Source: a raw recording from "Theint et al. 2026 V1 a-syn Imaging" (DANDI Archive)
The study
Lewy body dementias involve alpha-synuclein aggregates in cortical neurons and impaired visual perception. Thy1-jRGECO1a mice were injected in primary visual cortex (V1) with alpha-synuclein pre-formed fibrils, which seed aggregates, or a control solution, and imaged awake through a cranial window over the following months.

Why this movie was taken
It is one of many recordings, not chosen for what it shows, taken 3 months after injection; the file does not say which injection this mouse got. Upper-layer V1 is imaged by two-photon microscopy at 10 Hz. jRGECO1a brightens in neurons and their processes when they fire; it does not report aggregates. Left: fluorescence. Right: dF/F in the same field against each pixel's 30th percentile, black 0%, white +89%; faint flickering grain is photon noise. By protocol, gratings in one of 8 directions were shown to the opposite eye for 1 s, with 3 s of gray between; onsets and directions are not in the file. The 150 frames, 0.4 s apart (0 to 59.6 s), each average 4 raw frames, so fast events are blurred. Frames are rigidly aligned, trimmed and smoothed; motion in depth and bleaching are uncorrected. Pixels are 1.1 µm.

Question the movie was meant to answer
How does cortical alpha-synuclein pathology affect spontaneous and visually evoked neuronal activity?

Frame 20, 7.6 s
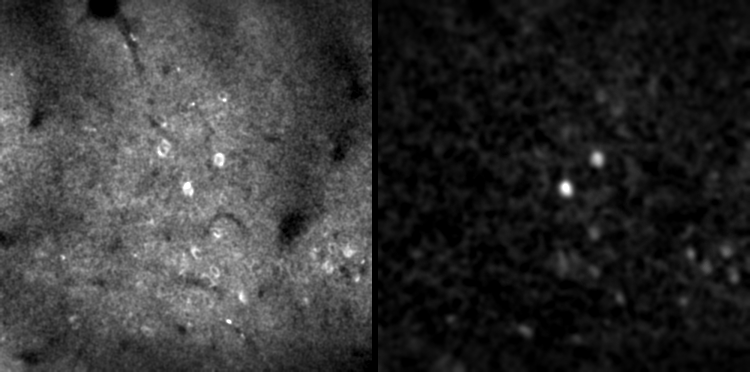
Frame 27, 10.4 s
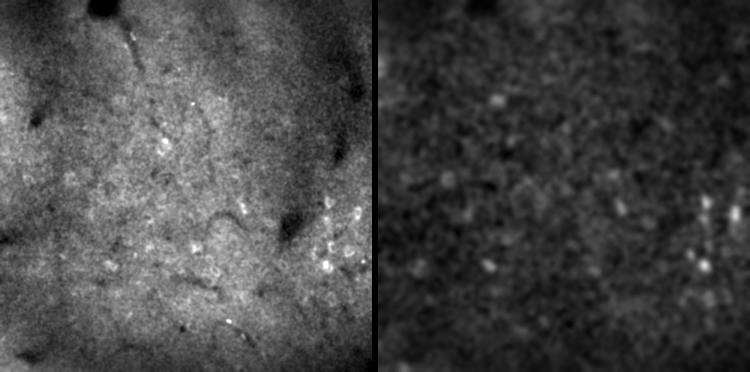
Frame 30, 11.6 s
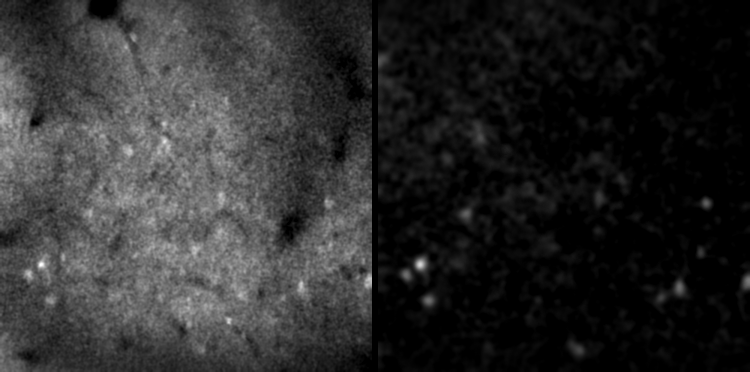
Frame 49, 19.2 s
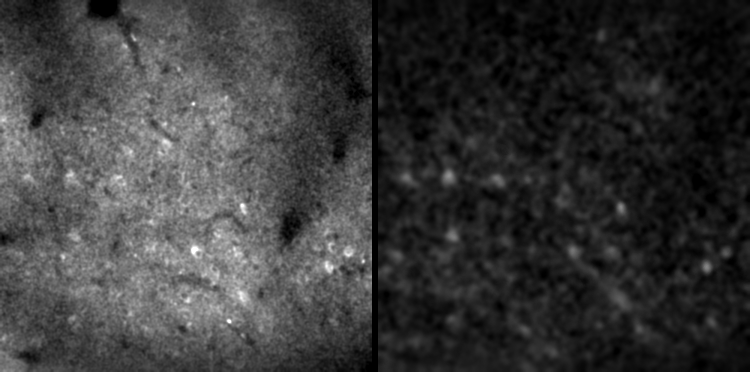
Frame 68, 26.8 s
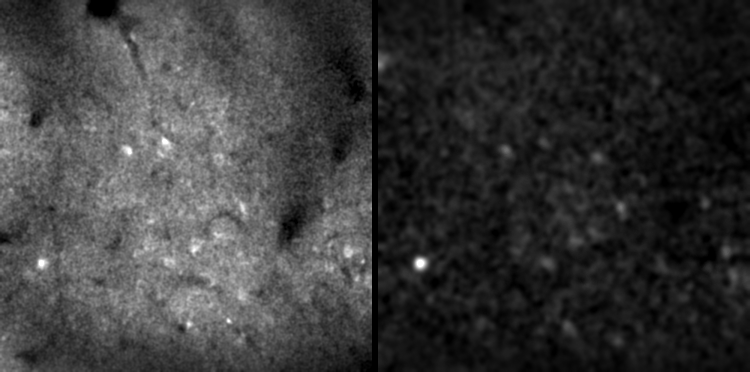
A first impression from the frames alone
One widely spaced set of neurons appears to be recalled together several times, off the 4 s and 16 s rhythms. The notes describe the central group, the vessel-side pair and the lower soma as separate events. Across the sheets the same positions return together. Four central positions coincide at 18.4, 40.8 and 50.8 s: two resting-bright cells, one below them and one to their upper left. The small lower soma is raised at 1.6, 18.4, 40.0-42.4 and 49.2-50.8 s. The vessel-side pair is strong at 1.6, 40.0-40.8 and 49.2-50.8 s and only weak at 18.4 s. The gaps (about 17, 22 and 10 s) fit neither the 4 s nor the 16 s period, and most of these moments come before or between neuropil peaks. A recurrent spontaneous or behaviour-driven ensemble, separate from the grating-driven cells, would explain this. Repeated return to a slightly different depth, with those somata in best focus, is the main alternative.

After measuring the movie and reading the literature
Scattered visual-cortex neurons light up together repeatedly
In one minute from one awake mouse watching moving stripes, about five scattered visual-cortex neurons brightened together four times, mostly not in step with the stripes; this is probably ordinary state-related group firing, though a small focus shift went with it and the cause could not be tested.

What cannot be tested comes first. The clip has no running, pupil, stimulus or treatment record, no calcium-independent channel and no z-stack. The set could not be found in any of five other movies: only the 6-month field of this mouse aligns, and there the cells are not identifiable.

What is seen is a real but looser set than reported. At least five of seven named cells are bright together in four events, at 0.4-1.6, 18.4, 40.0-41.6 and 49.6-50.8 s, where shifted traces give 0.4 events on average. Seventeen of 21 pairs are coupled, but the four that fail all lie in the central group that the reader emphasised. The core is one resting-bright cell, the upper-left cell, the vessel-side pair and the lower soma. Because the set was chosen from this movie, I also found sets automatically in one half and tested them in the other; both held (r 0.53 and 0.35). The events vary from one frame to about 6 s.

The reader's rhythm argument missed 32 s, one full cycle of eight directions. Population activity repeats best at that lag, and 18.4 and 50.8 s are one cycle apart. Still, six of the seven cells repeat poorly there (-0.14 to 0.32), while the cell below reaches 0.61 and 14 of 98 ROIs exceed 0.4. The core is therefore mostly off the stimulus, and that cell is not.

Focus remains the serious rival. Cell-free background follows the ensemble (r 0.80), separates on from off epochs, and when eight of its components are removed only r=0.16 remains. Static puncta lose about 4% contrast in the three long events. Against it, visible focus slips cost the puncta 11-13%, the on epochs share almost no background pattern (r at most 0.09), and members stay correlated at 0.41 after a far-background proxy is removed. The slip at frames 59-62 leaves the ensemble off, but its background pattern differs from the events, so it is only partial evidence. A small displacement probably accompanies real firing; I put depth as main cause at 25%.

Frame averaging, clipping and the one-minute excerpt limit timing, amplitude and the first onset, but do not produce the coactivity.

The best account, at 60%, is ordinary recruitment of a V1 subset by ongoing or movement-related state. The nearest opened paper, PMC8376248, already describes such recurrent ensembles in awake mouse visual cortex. Nothing new in principle is left, and no link to synuclein can be drawn. The source paper could not be opened.

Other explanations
1. Repeated return to a slightly different depth as the main cause, about 25%.
For: all four "against" items above; vessel-edge pixels separate left-out on/off epochs with AUC 0.96 (shift maximum 0.83) and other background with 1.00 (maximum 0.90); L and D nearly vanish when off.
Against: the puncta change in events (about 4%) is far smaller than in focus slips (1.24-1.28, 11-13%), and 18.4 s shows only 1.41. In the slip at frames 59-62 the background proxy reaches 1.7-2.1 with the ensemble at -0.9 to 0.1. That slip is only partial evidence, because its background pattern is uncorrelated with the on epochs (-0.07 to 0.02), so it may be a different displacement. Dark-pixel PC1 has r=0.15 with the ensemble, and lateral shift is <=0.1 px. Background also carries dendrite and neuropil calcium; in 4 of 5 other movies it tracks ROI PC1 at |r| 0.61-0.86, which fits calcium or motion alike.

2. One grating direction or orientation as the main cause, about 12%.
For: the 32 s repeat (8 directions x 4 s); 18.4 and 50.8 s are one cycle apart; weak activity at 8 and 26.4 s has partners at 40 and 58.8 s.
Against: ensemble r at 32 s is 0.21-0.26, rank 3-16 of 91 lags. Six of 7 cells have r32 -0.14 to 0.32; the same test finds C at 0.61 and 14 of 98 ROIs above 0.4 (about 1 expected). The first event has no partner at 32-35 s. Only 28 s of overlap exists, so this cannot be settled.

3. Noise, bleaching, clipping or display, under 3%. Excluded by surrogates and held-out halves.

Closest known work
- PMC8376248, nearest (opened by keyword passages): layer 2/3 ensembles in awake mouse visual cortex, spontaneous and grating-evoked, followed for weeks, with locomotion-correlated neurons. Same: a recurrent scattered V1 set. Differs: GCaMP, multiplane, behaviour recorded, no fibrils. What is left as new here: only the setting (jRGECO1a, a fibril-study mouse of unknown treatment), no new principle.
- PMC5030095 (opened by passages): 47% of V1 excitatory neurons locomotion-responsive during visual stimulation, 28% in darkness. Differs: running measured.
- PMC9534770 (opened by passages): ongoing assemblies distinct from evoked ones in awake mice. Differs: auditory cortex.
- PMC9512619 (opened by passages): fidgets evoke stereotyped response types in visual cortex. Differs: behaviour filmed.
- PMC7318612 (opened by passages): axial motion of several microns during running in V1 mimics synaptic activity; roughly 10 µm somata are said to change relatively little. Bears on the depth rival.
- PMC8643497 (opened by passages): striatal fibril seeding raises pairwise correlation during whisking in somatosensory cortex. Differs: area, route, known treatment.
- PMC11015011 (abstract only): visual onsembles and offsembles.

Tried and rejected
- First ROI for C hit a neighbour (112,184); corrected to (119,180).
- Neuropil rings contaminated by neighbouring members: excluded, r unchanged.
- Background PC1 as a pure depth gauge: rejected.
- Vessel-edge classifier as proof of depth change: not accepted, since the dilated mask includes neuropil.
- My first statement that puncta "hardly change" (1.378 vs 1.403) is corrected: about 4% against strict off epochs.
- 32 s cycle as full explanation: rejected for the core, accepted for C.
- Matching cells to the 6-month field: vessels match, cells do not; a rotation search gave no trustworthy match.
- Checks stopped on script errors; rerun as a check.

